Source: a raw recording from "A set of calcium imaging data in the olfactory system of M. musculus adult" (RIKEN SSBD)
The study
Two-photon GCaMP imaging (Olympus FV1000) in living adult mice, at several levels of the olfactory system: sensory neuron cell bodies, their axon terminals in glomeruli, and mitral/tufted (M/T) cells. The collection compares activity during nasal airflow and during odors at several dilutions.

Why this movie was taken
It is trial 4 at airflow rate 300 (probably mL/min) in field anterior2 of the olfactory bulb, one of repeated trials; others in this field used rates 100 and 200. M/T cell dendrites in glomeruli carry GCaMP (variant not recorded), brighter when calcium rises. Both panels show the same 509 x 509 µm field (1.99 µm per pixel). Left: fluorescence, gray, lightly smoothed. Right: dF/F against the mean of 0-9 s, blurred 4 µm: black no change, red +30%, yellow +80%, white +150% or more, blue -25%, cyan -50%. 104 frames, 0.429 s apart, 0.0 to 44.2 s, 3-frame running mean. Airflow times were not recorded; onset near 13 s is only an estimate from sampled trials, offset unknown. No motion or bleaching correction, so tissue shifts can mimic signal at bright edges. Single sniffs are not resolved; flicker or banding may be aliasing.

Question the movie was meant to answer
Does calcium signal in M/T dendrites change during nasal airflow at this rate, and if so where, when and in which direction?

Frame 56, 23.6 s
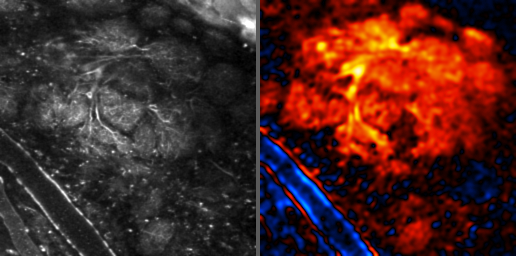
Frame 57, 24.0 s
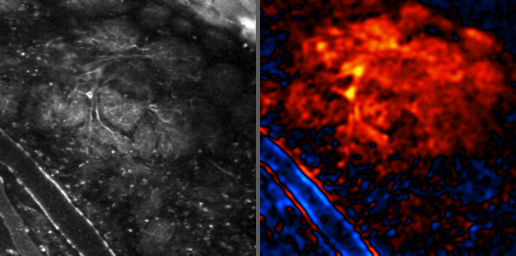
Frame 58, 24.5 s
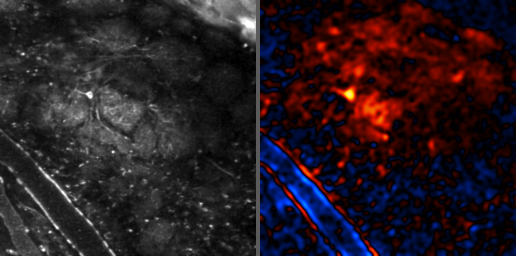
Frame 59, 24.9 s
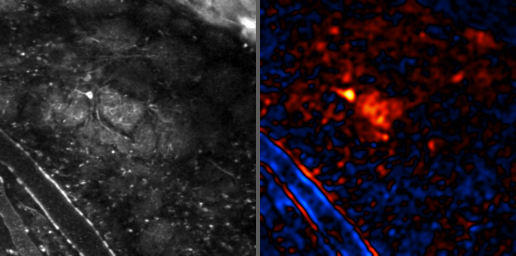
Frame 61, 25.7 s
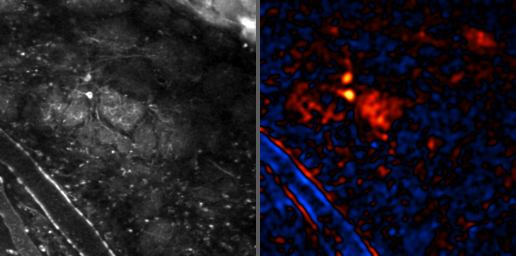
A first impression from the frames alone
Two adjacent small cells are active one after the other at the end of the drive. The triangular cell climbs from under +70% at 23.2 s to about +120% at 24.9 s. The second cell goes from about +30% at 24.9 s to about +115% by 27.5 s and holds until about 28.7 s, while the first declines. Off-responses are known but uncommon in juxtaglomerular cells. Staggered peaks in neighbouring somata suggest different latencies after offset, perhaps a short local sequence, but connection between them is only a guess. The notes report that both rise at the same time in other 300 trials.

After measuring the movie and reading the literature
Two neighbouring bulb cells fire in sequence after airflow
When an airflow pulse through the nose appears to end, two small neighbouring cells in one mouse's olfactory bulb light up one after the other, about 1.3 seconds apart and in the same order in all six trials examined, but whether one triggers the other is untested.

Untested first: airflow duration was never varied, stimulus times are missing, and there is no label, volume or silencing. Offset locking, cell type and any connection between the two cells are therefore inferences.

What is seen is firm. As most of the field dims at about 23.7 s, the triangular cell (A) brightens, and a second cell (B), 36 um away, follows. In the main movie A half-rises at 23.9 s and peaks at +164%; B half-rises at 25.7 s and peaks at +158%; baseline noise is about 2%. A precedes B in 6 of 6 trials at three flow rates, though weakly at 100 (A +22%, B +46%). The lag is 1.34 +/- 0.16 s. All six are trials of one pair in one animal. A field-wide search found 4 compact spots brightening after the fall in all 5 strong trials; only B is consistently late.

Processing cannot make this order. The running mean blurs both cells alike, and image shifts give at most 5%. Tissue did change during the drive, and landmarks near the cells match baseline less well at both peaks in the 300 trials (about 0.89). But later frames at the same focus index show B far dimmer in 5 of 6 trials; the sixth had no matched frames.

A is not a pure OFF cell: it is active during the drive and sometimes climbs before the fall. B's early hump is neuropil.

Rechecking went against two of my earlier statements. The late peaks of A and B covary across trials (r = 0.94), so independence is not shown. The adjacent glomerulus is not flat: at rate 300 it has a late hump that tracks B (r = 0.74-0.89), although this fails at 200 and 100. Flow rate could cause the covariation. The best account (about 0.6) is shared post-airflow drive with cell-specific latencies. A driving B (about 0.15) remains open; against it, B exceeds A at rate 100 and the lag does not shorten when A is stronger.

The nearest paper I opened is PMC3578271, which established juxtaglomerular OFF cells to odor, 3% of responders. PMC13066794 shows OFF ensembles lasting seconds in mitral/tufted glomeruli. The probable source, Iwata and colleagues 2017, could not be read, so whether it notes these cells is unknown. What remains new is a repeated order and lag in a single pair after airflow without added odor: a new case of a known kind. Varying airflow duration and labelling the two cells would decide it.

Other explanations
1. A drives B, directly or by a chain: about 0.15 (raised from 0.07). For: neighbours, fixed order, peaks covary at r = 0.94. Against: at rate 100 A falls to 0.22 and B to 0.46, so B exceeds A there although A is larger in most strong trials; lag does not shorten with a stronger A (r = +0.46, n = 6); 1.3 s is long for a direct synapse (established knowledge). Not excluded.

2. B follows the central glomerulus's late activity: about 0.1 as the whole account. For, and against my first draft, which called this glomerulus flat: it dips at 24-26 s and then humps to 0.45-0.56 near 28.7-29.2 s at rate 300, correlating with B over 25.3-36 s at r = 0.74, 0.87 and 0.89. Against: r falls to 0.21 and 0.37 at rate 200 and -0.72 at rate 100, and its hump is far smaller than B's. It may be the parent glomerulus; no process was traced.

3. Fixed delay from onset: about 0.05. Not tested, since duration never varied.

4. B a spontaneous burster reset by the stimulus: about 0.06. For: later excursions of 0.30-1.20 at 300 and 200. Against: at most 0.06 at 5-13 s in 6 of 6 trials.

5. Motion, focus or vessel: about 0.04. Focus-matched frames argue against it in 5 of 6 trials; a cell-specific z effect is untested.

6. Neuropil: explains B's early hump, not the late peaks, which are in raw traces.

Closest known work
NEAREST, opened: PMC3578271. Same: single juxtaglomerular cells in mouse with calcium rises at stimulus end; OFF cells were 3% of responders and followed offset when duration varied. Differs: odor rather than plain airflow, dye rather than GCaMP; the passages read give no fixed lag between neighbouring OFF cells. What is left as new: a repeated order with a lag near 1.3 s in one pair after airflow without added odor.

PMC13066794 (opened): Thy1-GCaMP6f M/T dendrites; distinct ON and OFF glomerular populations, OFF activity for seconds. Odor, pooled glomeruli, no cell-pair latency in the part read.

PMC4219419 (opened): occasional mitral off-responses, rare in glomerular interneurons.

PMC6397951 (opened): onset latencies glomerulus-specific within about 150 ms; onset, not offset. Some wide-field glomerular signals peak long after offset.

PMC6397952 (opened): M/T cells signalling concentration decrements, single-sniff scale.

PMC6597857 (opened): diverse inhalation-linked latencies, even in sister tufted cells.

PMC13116878 (opened): airflow and basal glomerular activity; no offset sequence in the passages read.

PMC10957668 (opened): nothing relevant found.

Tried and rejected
- Withdrawn: 'two independent responses'. Peaks covary at r = 0.94.
- Withdrawn: 'the adjacent glomerulus is flat'. It has a late hump at rate 300 that tracks B.
- Narrowed: 'lag independent of flow'. Means are 1.43 s (300, n = 3), 1.23 s (200, n = 2), 1.29 s (100, n = 1), too few to exclude a small dependence.
- First glomerulus ROI was misplaced (a check 'glom centre', disregarded); a data-driven mask was used in a check.
- A check stopped on a script error and was rerun as a check.
- Full annulus subtraction made B look suppressed during the drive (-0.2 to -0.35); a fitted weight leaves about -0.1, so inhibition is not claimed.
- Deconvolution lag is noisy (2.0 +/- 0.8 s), so half-rise was used.
- 'Both rise at the same time in other 300 trials' is wrong if it means synchrony: the stagger persists.

